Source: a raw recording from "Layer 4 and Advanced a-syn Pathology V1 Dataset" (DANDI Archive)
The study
Alpha-synuclein preformed fibrils, which seed Lewy-like aggregates, were injected into mouse primary visual cortex (V1), and neuronal calcium was imaged there in vivo months later. Thy1-jRGECO1a mice serve the advanced stage (11-13 months).

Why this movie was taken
It is one of many runs collected to follow V1 activity, not chosen for its content, and may be uneventful. Live mouse 1235, 11 months after injection; the file does not say whether it received fibrils or was a control. The run is labelled DG, read as drifting gratings; stimulus times are not stored. jRGECO1a, a red calcium indicator in excitatory neurons, brightens when they fire and does not label aggregates. Left: fluorescence, fixed contrast. Right: the same field as dF/F above each pixel's 30th percentile in the clip, 0% (black) to +51% (white); fine speckle is noise and embossed edges are tissue motion. Imaged at 10 Hz, 4 raw frames averaged per movie frame (0.4 s apart), 150 frames, 0-59.6 s, an excerpt (raw frames 831-1430 of 1500). Frames were rigidly aligned and smoothed in time and space, so brief or faint events may be blurred; bleaching was not corrected. Scale not recorded; orientation may be rotated or mirrored.

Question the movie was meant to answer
Does fluorescence in this V1 field change during the visual stimulation run, and if so where, when and by how much?

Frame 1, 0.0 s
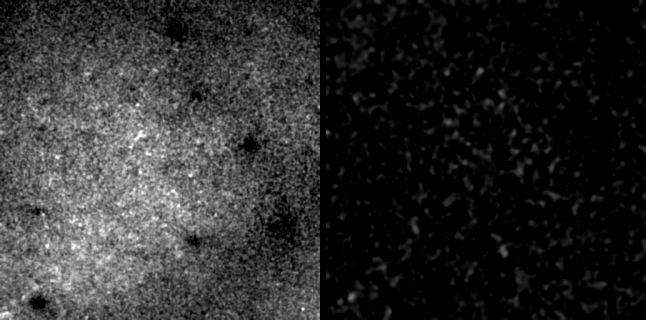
This is a patch of living mouse primary visual cortex in which excitatory neurons carry jRGECO1a. When such a neuron spikes, calcium enters through voltage-gated channels, binds the indicator and rapidly brightens it. The signal then falls as calcium is pumped out, with a half-time of about 0.1-0.2 s after grating responses in V1 of other Thy1-jRGECO1a mice [PMC6181368]. In healthy V1, drifting gratings drive orientation-tuned subsets of neurons, along with the surrounding mesh of dendrites and axons. The run asks whether this field still shows such responses 11 months after injection, in an animal whose treatment (fibril or control) is unknown and whose aggregates, if any, are invisible here.

The tissue looks dominated by neuropil: a diffuse, grainy glow with small bright puncta and one short branched element, probably pieces of dendrite or axon, and few if any cell bodies that can be outlined with confidence. The rounded dark gaps are probably blood vessels cut across, which lack indicator.

At this moment the network appears near its resting level. The dF/F map is almost black, with only faint, scattered speckle at noise level and no cell-shaped or field-wide rise. Sparse firing could still be hidden by the noise and smoothing, and whether a grating is on is unknown.

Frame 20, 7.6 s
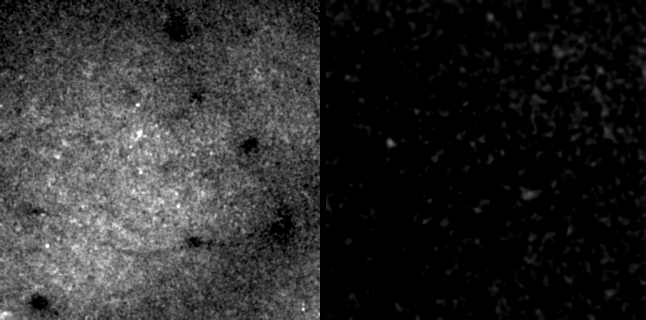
The local network shows no strong visual response in these first seconds; its diffuse calcium signal only fluctuates weakly. The neuropil lifts by about 4% dF/F across much of the field around 1.2-2.4 s, falls back by 3.2 s, lifts again to about 6% near 6.0 s and is at its lowest level so far at 7.2-7.6 s. Weak shared input to many dendrites and axons could cause this, but so could slight axial brain movement or changing blood volume, and without stimulus times it cannot be tied to a grating.

A few compact spots brighten at different sites and fade, including one still faintly visible now on the left side of the field. Some barely exceed the speckle, but one in the lower-left corner at 3.2-3.6 s and one on the branched element at 5.6-6.0 s reach about 40-45% for under a second. They could be brief calcium entry in single processes or small cells.

A thin dark line now also joins the lower vessel gap on the side toward the large right-hand vessel, probably a capillary running within the plane. The arm on the opposite side was visible from the start, which supports the vessel reading; the newly clear segment suggests a small focus shift.

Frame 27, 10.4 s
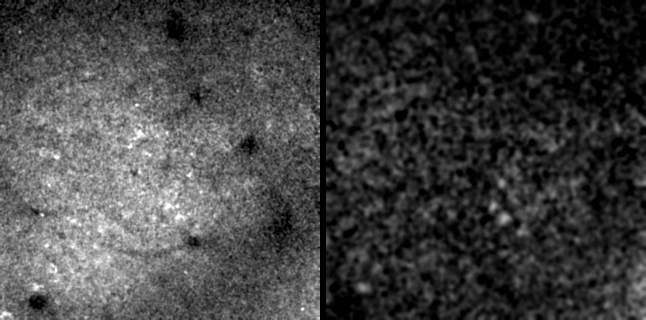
The neuropil's diffuse signal rises again, to a level close to the lift at 6.0 s. It builds from about 9.6 s to a field average near 7% dF/F at 10.0-10.4 s, strongest at the lower right (about 10%), while the top right, which had lifted faintly around 8.0-8.8 s, takes least part. Synchronous input to many dendrites and axons could do this, perhaps driven by a grating. However, the vessels change too: the capillary fades on the right side of the lower gap and the large right-hand gap softens, so the focal plane has probably shifted and may explain part of the rise.

Small structures also flicker individually. The left-hand spot strengthens to about 40% at 8.0-8.4 s, then fades by 9.6 s. Another in the upper centre peaks near 9.6 s and is gone by 10.4 s, when a cluster brightens above the lower vessel. Such second-long, unsynchronised events fit calcium transients in single processes or small cells, though structures drifting through focus could look similar.

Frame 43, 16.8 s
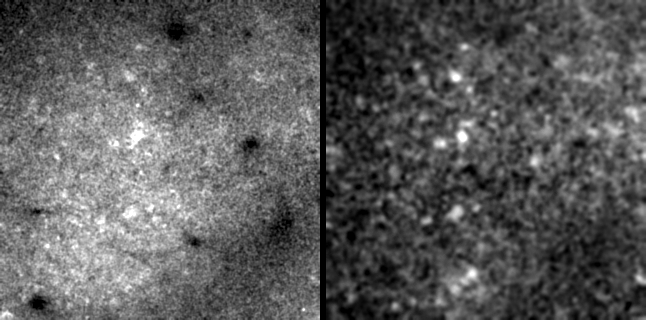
The local network now shows its largest diffuse rise so far, the second within three seconds. The neuropil's earlier lift is gone by 12.8 s. It then climbs to a field average of about 10% dF/F at 14.0-14.4 s, stronger than at 10.4 s and highest on the upper right, and falls back to baseline by 15.6 s. By 16.8 s it has risen again, to about 15% overall and about 20% on the upper right, the side least involved at 10.4 s. Shared input, perhaps from a grating, could do this. The capillary beside the lower vessel keeps much of its contrast, but new small outlines appear in the texture, so a shift in focal depth may also contribute.

The compact signals are better evidence for local activity. One at the branched element brightens by 14.0 s, stays bright to 15.6 s while the surrounding neuropil goes dark, weakens at 16.0 s and is back at the display limit by 16.8 s. One in the lower centre is faint by 15.2-15.6 s and strong at 16.8 s. A brightness change shared by the whole field would not pick out single sites, so these are probably calcium entry in individual processes or small cells, although local focus drift remains possible.

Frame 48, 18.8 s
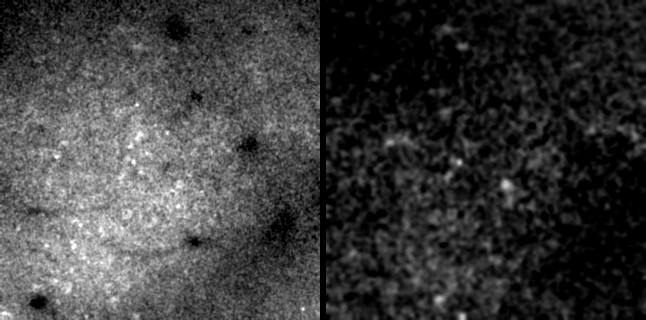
The neuropil's diffuse rise grows to the largest of the run so far, a field average near 20% dF/F at 17.2-17.6 s, then falls to about 5% by 18.8 s. The lower left keeps the most signal, about 8%, while the upper left is nearly dark. A fall over about a second fits calcium being cleared as shared input wanes. However, the small vessel above centre darkens and sharpens as the glow fades, so the focal plane is probably shifting again.

Compact structures brighten in turn rather than together. The branched element and several small cell-like outlines beside it are strongest at 17.2-17.6 s. A spot beside the middle right-hand vessel is at the +51% display limit from 17.2 to 18.0 s and mostly gone by 18.8 s, while another in the centre brightens at 18.0-18.4 s as the neuropil darkens. Asynchronous activity in neighbouring cells or processes could do this. However, the brightest point passes from the branched element to an adjacent site by 17.6-18.0 s, which could be either a second structure becoming active or an oblique one crossing focus, so drift in depth has to be weighed for the compact signals too.

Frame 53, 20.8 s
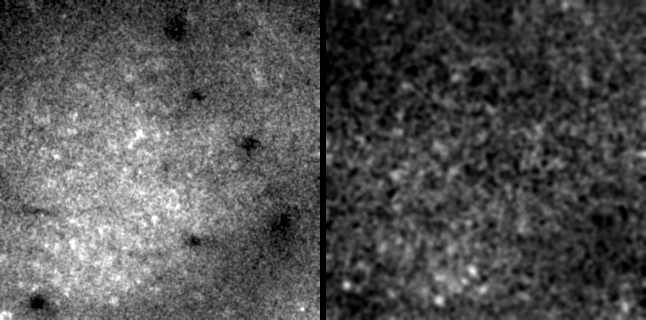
The neuropil does not return fully to rest: it holds at about 5% dF/F from 18.8 to 19.6 s, mainly in the lower left. It then brightens again, first at the top right around 20.0 s and across most of the field by 20.8 s, to roughly 12%, still below the peak of the preceding rise.

Renewed shared input could cause this, but the tissue's structure changes too. The capillary beside the lower vessel grows fainter between 18.8 and 20.0 s, before the broad lift. The large right-hand vessel gap then contracts, and the branched element changes from separate puncta back into a continuous shape with little dF/F rise of its own. The capillary did not fade with the earlier rises, so it gives no simple measure of depth, but a change in focal plane remains a likely contributor here.

The central spot fades over about a second, as a waning burst of calcium transients might. A small cluster near the lower edge brightens at 20.4-20.8 s, possibly through local calcium entry, although new structures entering focus would look similar.

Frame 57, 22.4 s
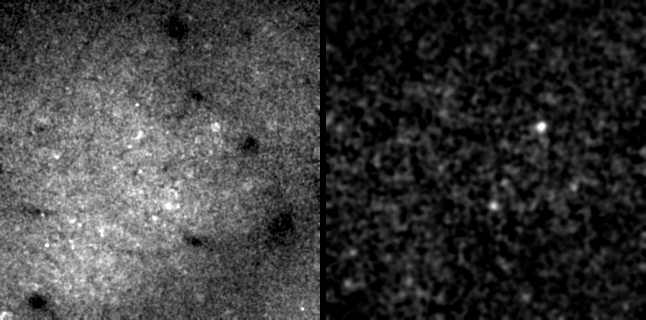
The neuropil's diffuse signal strengthens to a field average of about 15% dF/F at 21.2-21.6 s, and 17-19% in the lower field, then drops to about 10% at 22.0 s and 4% at 22.4 s. Calcium clearance after shared input could produce this fall, but the tissue again changes with it: sharp puncta replace the hazier texture and the branched element breaks back into separate points. A return to another depth may therefore explain part of the drop.

At the height of the rise, a bright point and a thin, bent process beside it stand out in the centre, as a stretch of dendrite or axon filling with calcium, or coming into focus, would. As they fade, a compact structure near the right-hand middle vessel brightens by 22.0 s to the display limit and persists, and a second, in the lower centre, is clear by 22.4 s. These could be local calcium transients, but spots also emerged as the neuropil darkened at 18.4 s, so depth-dependent visibility is at least as likely.

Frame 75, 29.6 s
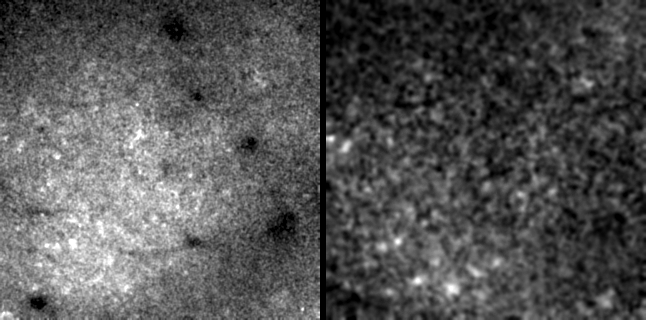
The neuropil settles near its resting level from about 22.8 to 25.2 s, then rises twice. The first lift, at 26.0-26.4 s, is moderate (about 8% dF/F), spans most of the field and is gone by 27.2 s. The second, at 29.6 s, averages about 13% and is strongest in the lower field, around 15-16%, where several compact structures brighten together at the left, along with a pair at the left edge. Shared input to neighbouring processes could produce such a regional cluster, perhaps driven by a grating.

The capillary beside the lower vessel stays visible at 26.0 and 29.6 s, so the rises do not depend on its fading. Depth drift is not excluded, however: the large right-hand vessel sharpens and new texture appears at the upper right by 29.6 s.

Between lifts, the spot near the right-hand middle vessel is gone by 23.6 s, a left-hand spot stands out at 27.2 s and a central one at 28.4 s, probably brief local calcium entry or structures crossing focus.

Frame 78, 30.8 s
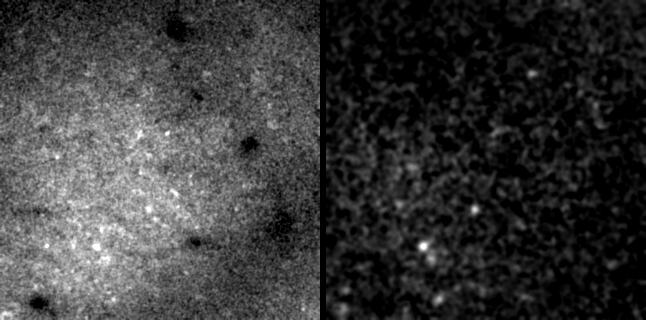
The neuropil's rise ends within about a second. Its signal holds at about 13% dF/F at 30.0 s, spread more evenly through the left and lower field while the lower-left cluster and left-edge pair dim, then falls to about 9% at 30.4 s and 4% at 30.8 s, with the lower left last to fade. Calcium clearance after shared input could do this, but the large right-hand vessel blurs and the branched element loses its continuous shape over the same interval, so the focal plane has probably moved again. The capillary beside the lower vessel hardly changes as the neuropil darkens, so it does not report the diffuse signal.

Three compact structures brighten against this fall. One in the lower left appears at 30.4 s and stays near the display limit, with a fainter neighbour clearer by 30.8 s; another in the lower centre strengthens over the same frames, and a third emerges beyond the small upper vessel by 30.8 s. Local calcium entry in single processes or small cells would fit, but so would structures brought into focus by the shift.

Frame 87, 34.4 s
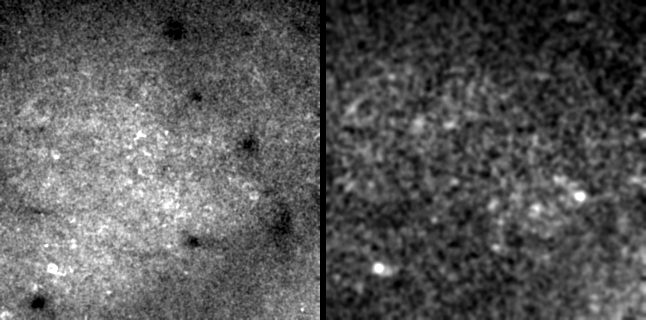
The local network falls to one of its quietest states by 32.4-32.8 s, then brightens again. On the way down, the lower-left spot fades first and the one beyond the small upper vessel peaks near 31.2 s, while the lower-centre spot and another just above the lower vessel last until about 32.0 s. That staggered decay fits separate calcium transients, or structures leaving focus at different depths.

The neuropil lifts faintly at 33.6 s and averages about 14% dF/F by 34.4 s, most at the lower right (about 20%) and least at the top. Two compact structures, in the lower left and beside the large right-hand vessel, reach the display limit, above a patchy right-of-centre cluster. The lower-left one has the size and rim of a small cell body. Shared input with strong local calcium entry could do this. However, a thin capillary-like line joining the small upper vessel from 32.0 s vanishes by 34.4 s, and the large vessel narrows, so depth has probably shifted again. A faint ring newly visible at the upper left could be another cell body with a nucleus lacking indicator, and its appearance also suggests a different plane.

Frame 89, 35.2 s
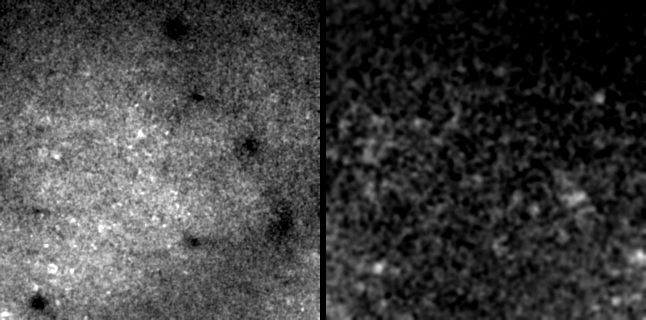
The local network's diffuse calcium signal roughly halves within about 0.8 s. The neuropil dims first along the top and upper right, which reaches baseline by 35.2 s, while the lower field keeps about 8-11% dF/F. Calcium clearance after shared input could do this, but the small upper vessel flattens and the upper-left ring loses its outline, so depth has probably shifted again.

The two brightest compact structures outlast the neuropil's first drop, staying near the display limit at 34.8 s, then fade differently. The lower-left one dims from the limit to about 40% yet keeps its small ring-like outline in the fluorescence, which favours calcium clearing from a structure still in focus. The one beside the large right-hand vessel loses its sharp point and leaves a broader, displaced patch, which fits movement out of focus better. Meanwhile a spot at the lower right edge brightens, probably through local calcium entry or by entering the focal plane.

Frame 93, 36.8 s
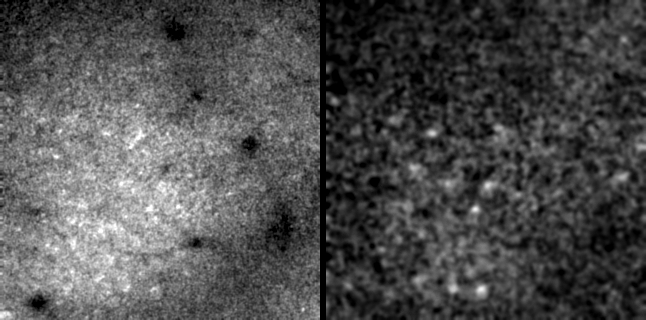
The local network only partly quietens, to about 3% dF/F at 35.6 s with the lower field still raised. Its neuropil then brightens again, weakly at 36.0 s and to about 11% on average by 36.8 s, least at the upper left. Shared input could drive this, but the branched element again merges from separate points into a continuous oblique process, and the middle right-hand vessel sharpens, so the focal plane has probably moved too.

The lower-left structure keeps about 20% dF/F and a visible rim at 35.6 s; both fade to near background by 36.4 s. Their joint decline does not separate calcium clearance from loss of focus.

A pair near the lower edge brightens from 36.0 s, one member first, ahead of most of the neuropil rise, and central spots join at 36.4-36.8 s. Local calcium entry could explain this staggered onset. However, a lower-edge cluster also appeared at 20.4-20.8 s, when the branched element became continuous, and one site is shared, so a return to a similar depth is a serious alternative.

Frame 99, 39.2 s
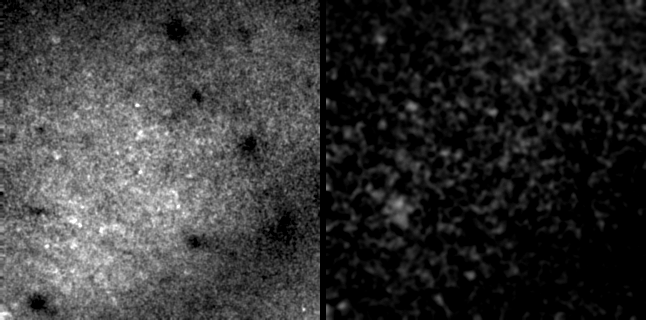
The local network holds its diffuse calcium signal at roughly 10-15% dF/F until about 38.4 s, then loses most of it by 39.2 s, darkening first at the lower right and leaving a weak remnant at the upper right and left. Calcium clearance after shared input could produce this fall. The branched element breaks from a continuous process into points by 37.6 s while the neuropil stays raised, so its shape does not track the diffuse signal closely.

Compact structures brighten in sequence during the plateau. The lower-edge pair fades one member at a time, a central spot peaks around 37.2-37.6 s, and a short elongated process at the lower left lights up at 37.6-38.0 s, as a stretch of dendrite or axon filling with calcium might. Several central spots are then bright together at 38.0-38.4 s, and a left-hand one outlasts the neuropil to 38.8 s before becoming a broad, dim patch. Such staggering fits local calcium entry, but with the plane shifting, successive structures crossing focus remain a serious alternative.

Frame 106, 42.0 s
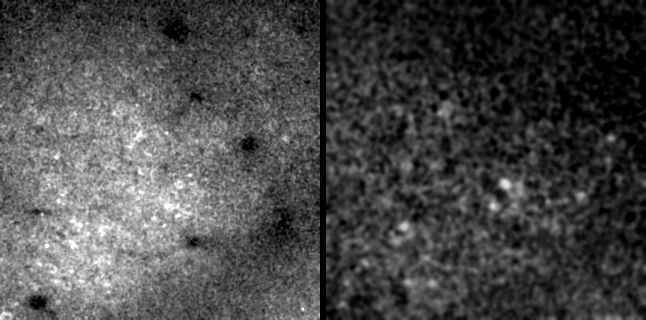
The local network reaches one of its quietest states at 40.8-41.2 s, then its neuropil brightens again. The diffuse signal lifts first in the lower, left and central field at 41.6 s and reaches roughly 10-15% dF/F there by 42.0 s, staying weakest at the top right. Renewed shared input could cause this. However, the branched element regains a more continuous shape and the small upper vessel flattens by 41.2 s, before the rise, so a change in depth remains a likely contributor.

On the way down, the broad left-hand patch becomes irregular and fades by 40.8 s, while a central pair flashes at 40.0 s, one member near the display limit, and is gone by 40.8 s. During the quiet phase, spots near the lower edge and to the right of the middle right-hand vessel stay visible, so single sites again brighten apart from the neuropil.

As the diffuse signal returns, a small hook-shaped lower-left structure strengthens progressively from 41.2 s and another central pair brightens at 42.0 s, probably through local calcium entry or by entering focus.

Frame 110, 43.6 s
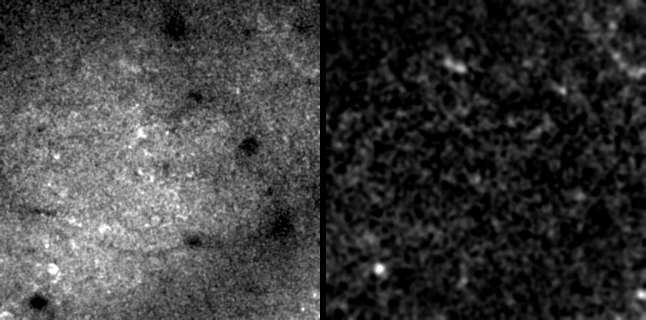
The local network's diffuse calcium signal wanes. The neuropil peaks at about 11% dF/F at 42.4 s, then declines to about 6% at 43.2 s and 5% at 43.6 s, as a gradual loss of shared input would produce. The central pair and hook-shaped structure fade largely by 42.8 s, while a spot below the middle right-hand vessel lasts until 43.2 s.

Against this decline, a compact ring-like structure above the lower-left vessel flares to the display limit by 42.8 s and stays bright. It is the site that flared at 34.4-34.8 s, and the spot below the middle right-hand vessel is also the one beside the large vessel that flared with it then. The same two small cells may therefore have fired again, nearly together. However, the ring becomes clearer in the fluorescence as it brightens, so the tissue may instead have returned to the depth where both sites are in focus.

At 43.6 s, a curved, thread-like process at the upper right and short segments across the upper field emerge together. New fluorescent texture accompanies them and the branched element condenses, so a depth shift probably reveals these processes more than synchronous firing does.

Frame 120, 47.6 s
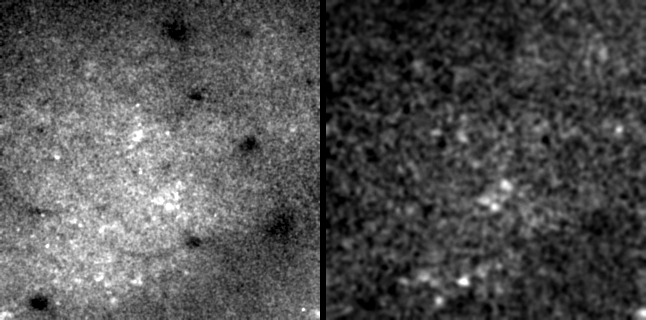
The local network returns to its resting level by 44.4-44.8 s, then recovers in two steps. The ring-like structure loses both its dF/F signal and its fluorescent outline by 44.4 s, and the upper-right process vanishes with it. Their joint disappearance within 0.8 s is at least as consistent with loss of focus as with calcium clearance, and weakens the case for a sustained calcium rise in the ring.

The neuropil lifts to about 8% dF/F at 46.0 s, most at the upper left, dips to about 2% at 46.8 s, then brightens to about 12% across the field by 47.6 s. A lower-edge spot leads from 46.4 s; by 47.6 s it has dimmed while its neighbours brighten, and a tight central cluster of small ring-like outlines, probably cell bodies, lights up. Shared input with local calcium entry could explain this, and the capillary beside the lower vessel stays visible throughout. However, a lower-edge group also appeared near 20.4 and 36.8 s, so the same structures may be either active again or returning to focus.

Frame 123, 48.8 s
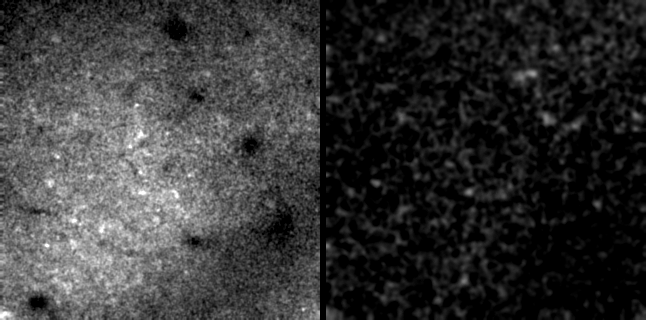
The local network's diffuse calcium signal peaks at about 13% dF/F at 48.0 s, slightly stronger at the upper right. It halves by 48.4 s, leaving a remnant in the central and lower-left neuropil, and is near 2% at 48.8 s. Waning shared input followed by clearance could produce this fall.

The compact structures do not all follow. The central cluster has largely gone by 48.4 s, along with the neuropil. At the lower edge, one spot still stands out at 48.4 s and fades by 48.8 s, while its neighbour falls to about half its peak contrast without vanishing. This staggered decline fits separate calcium transients better than one abrupt loss of focus. The landmarks are mixed: a thin dark line reappears at the small upper vessel and the left-edge one sharpens, but the capillary beside the lower vessel hardly changes, so a depth shift may contribute without explaining every site.

A small pair above and to the right of the small upper vessel emerges from 48.4 s against the darkening neuropil. One member occupies the site that brightened at 30.8-31.6 s, so the same structure is probably active again or back in focus.

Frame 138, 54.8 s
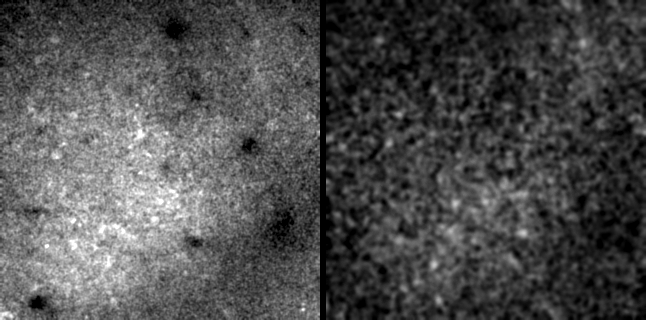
The local network stays mostly quiet for several seconds while a few small structures activate or cross focus, then its neuropil brightens again. The diffuse signal lifts by only about 4% dF/F near 50.4 and 52.4 s, mainly in the lower field, is near baseline at 53.2-53.6 s, and reaches about 11% by 54.8 s, strongest in the lower centre. Shared input could cause this, but the small upper vessel and left-edge dark line soften as it rises, so depth has probably changed.

The ring-like structure above the lower-left vessel flares for a third time, at the site of the 34.4 and 42.8-43.6 s events. It brightens gradually from about 50 s, is at the display limit at 52.0-52.8 s and falls to about 10% by 53.6 s. The left-edge line stays visible throughout, so repeated firing of one small cell regains some support. However, an onset over about two seconds is slow for a single transient, and successive flares about 9 s apart could reflect one depth revisited. A neighbour at 52.8 s and another lower-field spot at 53.6 s occupy different positions, suggesting separate structures rather than a spreading signal.

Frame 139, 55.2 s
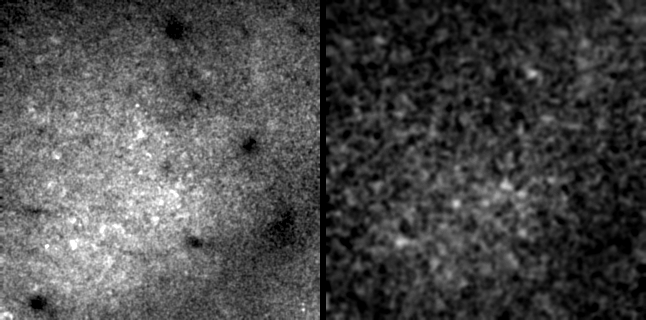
The local network keeps its diffuse calcium signal through the lower centre, while the neuropil at the upper right and along the right side dims slightly. The field average slips from about 11% to 10% dF/F, so the rise is no longer growing and any shared input may already be easing, although a 0.4 s step is too short to separate that from noise.

Single sites change in opposite directions without moving. The lower-left structure beside the dark gap and a central site strengthen from faint signals, another central spot persists, and two lower-field spots weaken. Separate calcium entry and clearance in small cells or processes would fit. The lower-left site lies apart from the ring-like structure that flared at 52.0-52.8 s, which now stays at background. It instead matches one of the lower-left cluster active at 29.2-30.0 s.

However, a spot above and to the right of the small upper vessel brightens in the fluorescence too, at a site where one of a pair emerged at 48.4 s. That vessel darkens and the large right-hand gap narrows, so a modest depth shift could be bringing the same structures back into focus.

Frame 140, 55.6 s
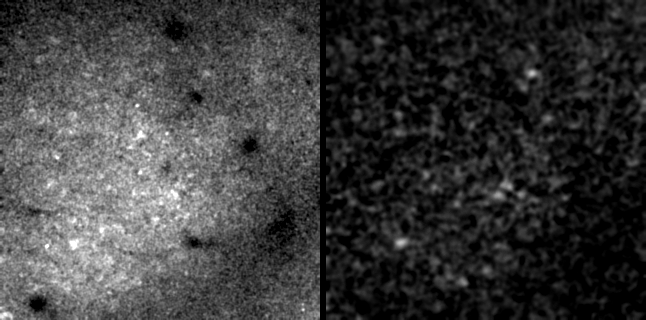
The local network loses most of its diffuse calcium signal within 0.4 s. The neuropil darkens across nearly the whole field, including the lower centre that had held up at 55.2 s, with only a weak remnant on the left and in the centre. This supports the earlier hint that the rise was easing. Clearance after shared input could contribute, but the capillary beside the lower vessel reappears and the left-edge line becomes clearer, so a depth change probably accounts for part of the drop.

Several compact structures do not follow the neuropil. The lower-left structure and the one above and to the right of the small upper vessel stay bright in place, and a site within the central cluster strengthens as the separate central spot to its left dims. Calcium persisting in individual small cells or processes would fit, although structures that remain in focus through the shift could look the same. Two faint spots near the lower edge emerge, too weak to call firing.

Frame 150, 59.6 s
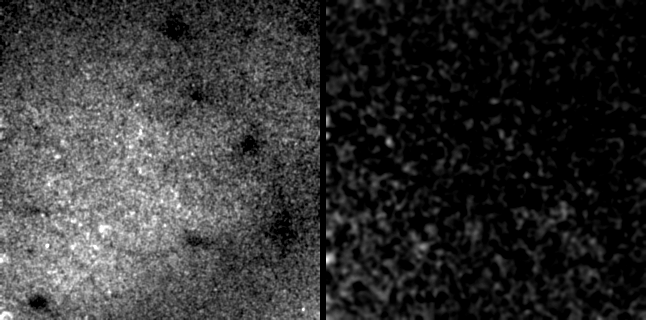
The local network drops into a quiet state that lasts most of this interval. By 56.4 s the neuropil is slightly below baseline, and the lower-left structure and the one above the small upper vessel have lost most of their signal too. The lower-left site's outline remains faintly visible at 56.4 s, so calcium clearance may contribute, though clearer vessels suggest a depth shift as well.

A few left-hand structures then brighten in turn. One at the left edge appears by 57.6 s, reaches the display limit at 58.0-58.4 s and persists; a spot higher up weakens by 58.8 s as its neighbour brightens. Local calcium entry would fit, but the edge structure could simply have moved into view.

Most of the larger rises followed one another about 4 s apart, yet no comparable one arrives around 59 s. At 59.6 s only the lower-left and lower neuropil lifts, by a few percent, and higher noise in this last frame makes renewed input uncertain. The clip therefore ends with recurrent fluctuations but no demonstrable grating response.

